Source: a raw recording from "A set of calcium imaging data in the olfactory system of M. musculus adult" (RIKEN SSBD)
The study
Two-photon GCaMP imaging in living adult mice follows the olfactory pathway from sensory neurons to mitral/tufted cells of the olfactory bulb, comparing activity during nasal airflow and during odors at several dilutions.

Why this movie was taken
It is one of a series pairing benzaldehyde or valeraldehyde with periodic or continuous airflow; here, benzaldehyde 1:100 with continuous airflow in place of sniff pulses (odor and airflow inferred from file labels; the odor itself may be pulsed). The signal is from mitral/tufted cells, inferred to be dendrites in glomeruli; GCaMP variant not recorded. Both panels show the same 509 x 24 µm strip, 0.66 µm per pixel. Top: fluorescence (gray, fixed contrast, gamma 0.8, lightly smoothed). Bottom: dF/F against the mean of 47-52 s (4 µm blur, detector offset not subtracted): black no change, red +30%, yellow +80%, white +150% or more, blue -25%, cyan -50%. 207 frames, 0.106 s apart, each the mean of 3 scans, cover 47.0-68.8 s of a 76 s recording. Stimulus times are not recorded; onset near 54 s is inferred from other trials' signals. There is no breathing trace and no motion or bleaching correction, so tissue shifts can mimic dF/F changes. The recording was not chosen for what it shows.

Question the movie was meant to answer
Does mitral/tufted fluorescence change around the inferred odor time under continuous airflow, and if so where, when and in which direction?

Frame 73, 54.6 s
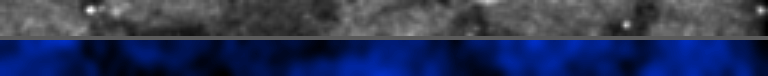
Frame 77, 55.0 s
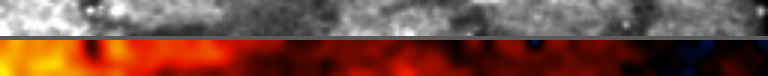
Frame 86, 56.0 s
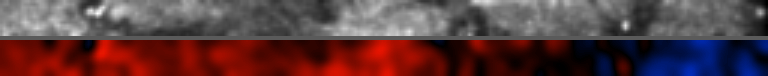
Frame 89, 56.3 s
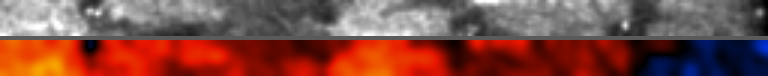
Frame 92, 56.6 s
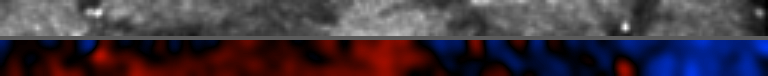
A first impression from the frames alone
A brief strip-wide fall precedes the first odor excitation. Seen: all stretches fall together at 54.6 s, reaching about -20% in the central and right stretches by 54.8 s, just as the far-left turns upward. The pre-odor fluctuations never lowered every stretch at once. The notes report the same dip in a repeat trial and before excitation in valeraldehyde trials. Inference: it could report a gap in tonic airflow drive at valve switching, or fast widespread inhibition arriving before visible excitation. If it is an airflow gap, its depth would measure how much resting dendritic calcium depends on flow. The left may dip least only because its excitation comes earliest.

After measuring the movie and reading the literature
Brief activity dip as the odor switches on
In four of four steady-airflow trials from one imaged strip, mouse smell-relay neurons dim for about a third of a second around the time odor excitation begins, close to a small sideways jolt of the tissue; an airflow disturbance at the switch is the likeliest cause, but this is untested.

First, what is missing: no clean-air switch, pressure trace or reference channel was offered, so the cause of this dip is untested. All six movies appear to show one strip.

Under steady airflow, mitral and tufted dendrites keep a resting fluorescence that falls just before odor excitation. In the main movie all six stretches drop by 11-23% at 54.63 s, and the centre and right reach -28 to -35% by 54.84 s. The strip mean is 8.5 baseline SDs down, and every stretch is low together as never before odor. Frame averaging and the unknown offset cannot create this. A brief focus change could contribute and is not excluded.

The three central and right stretches dip in 4 of 4 continuous trials, by 15-32% for about 0.3 s. The six-stretch fall occurs in 2 of 4, both benzaldehyde. Of two periodic-flow trials, one shows a broad loss of part of a sniff cycle and the other a loss mainly in the centre.

A step of roughly half a micron in tissue position appears near stimulus time in 6 of 6 movies. Imposed brightness changes do not reproduce it. In 3 of 4 continuous trials the dip starts one frame after this step at every threshold tried, although stimulus time varies. In the main movie the step is dated before or after the dip depending on threshold, so the order is open there. One frame is also the time resolution.

A disturbance of flow or pressure at switching fits a mechanical event near the dip, and periodic-flow troughs show that flow pauses can lower this signal comparably. Excitation follows the dip sooner with valeraldehyde, which may cut its dip short. I put this at 60%. Displacement alone is unlikely: it persists and grows while fluorescence recovers, and explains at most 4% of the dip pattern.

Several measurements favour fast inhibition instead (28%). The dip is deeper with benzaldehyde, which later suppresses the far right. One periodic trial loses mainly the centre. No second dip follows odor end in 4 of 4 trials. Dip maps match the periodic-flow maps only partly. Against inhibition, the benzaldehyde fall includes the glomeruli about to be most excited, some 0.3 s ahead.

The nearest paper opened, PMC3027679, shows that bulb activity depends on nasal flow; PMC6597857 reports sparse suppression linked to inhalation. What remains is a brief fall at odor switching, in one strip. The likely source paper could not be opened. The practical point is a caution: responses timed from odor onset in these trials may include a switching transient.

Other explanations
1. Fast widespread inhibition before visible excitation, about 28%. For: the dip is deeper in Bz, which later holds the far right at about -20 to -30%, whereas Val does not; the far-right fall is slower in Val; 136 dip map against the 138 odor map r 0.78; loss in 143 is centred on one region while the far left rises; no dip at odor end. Against: it must act about 0.3 s before any excitation seen in the strip in Bz, including in the glomeruli about to be most excited; 137 dip map against the same odor map only r 0.29. n = 2 per odor, trial order confounded.

2. Change from continuous to pulsed flow, the dip being the first off-phase (a variant inside the 60%). For: responses pulse at 1.67 Hz during odor in 4 of 4 continuous trials. Against: the far-right pulsation is weak there (0.035-0.063 against 0.13-0.15 in periodic trials).

3. Tissue motion or focus change alone, about 8%. For: a lateral step accompanies the dip and fine-texture correlation falls (136: 0.93 to 0.84). Against: the step persists and grows while fluorescence recovers; later displacement is several times larger with dF within about 8% in Bz (19% in Val); texture correlation also falls in ordinary troughs, though less (0.92 against 0.95). A transient axial movement is not excluded.

4. Chance or other, about 4%: negligible for 136 and 137, larger for the whole-strip measure in 140 and 141.

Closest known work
NEAREST, PMC3027679 (passages read): rat, artificial nasal flow; flow off removes the respiration-related slow field rhythm, and continuous flow makes mitral cells fire continuously (the latter cited from earlier work). Same: bulb output depends on flow. Different: electrophysiology, no brief fall at odor switching.

PMC13116878 (passages read): mouse glomerular basal calcium falls after nostril plugging. Same: resting calcium depends on airflow. Different: 40-80 min plugging, awake, mixed cell types.

PMC6597857 (passages read): artificial inhalation, GCaMP6f; inhalation-linked suppression in 9% of mitral and 2% of superficial tufted responses, sometimes with clean air. Same: phasic suppression. Different: sparse, not strip-wide, not at switching.

PMC12506969 (passages read): mice detect airflow by nose with bulb inhibition involved. Different: behaviour, no pre-odor dip.

PMC6596515 not available.

LEFT AS NEW: only the 0.3 s fall at odor switching under continuous flow, in one strip, with its cause unknown.

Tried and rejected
- Puncta as calcium-insensitive reference: clipped, small and off their spots in the second trial; unusable.
- Darkest pixels as offset estimate: 0.077 base, 0.067-0.074 at f73-75 in 136; no usable zero.
- Shared fluorescence floor of dips and periodic troughs: not consistent across stretches and trials.
- Dip-map correlations to separate flow from inhibition: inconsistent between repeats.
- 'Dip one frame after the step in 4 of 4', stated in my first draft: narrowed to 3 of 4, since 136 depends on threshold.
- Second dip at odor end: absent in 4 of 4.
- Script with a syntax error was rerun; the search quota ended at a check.

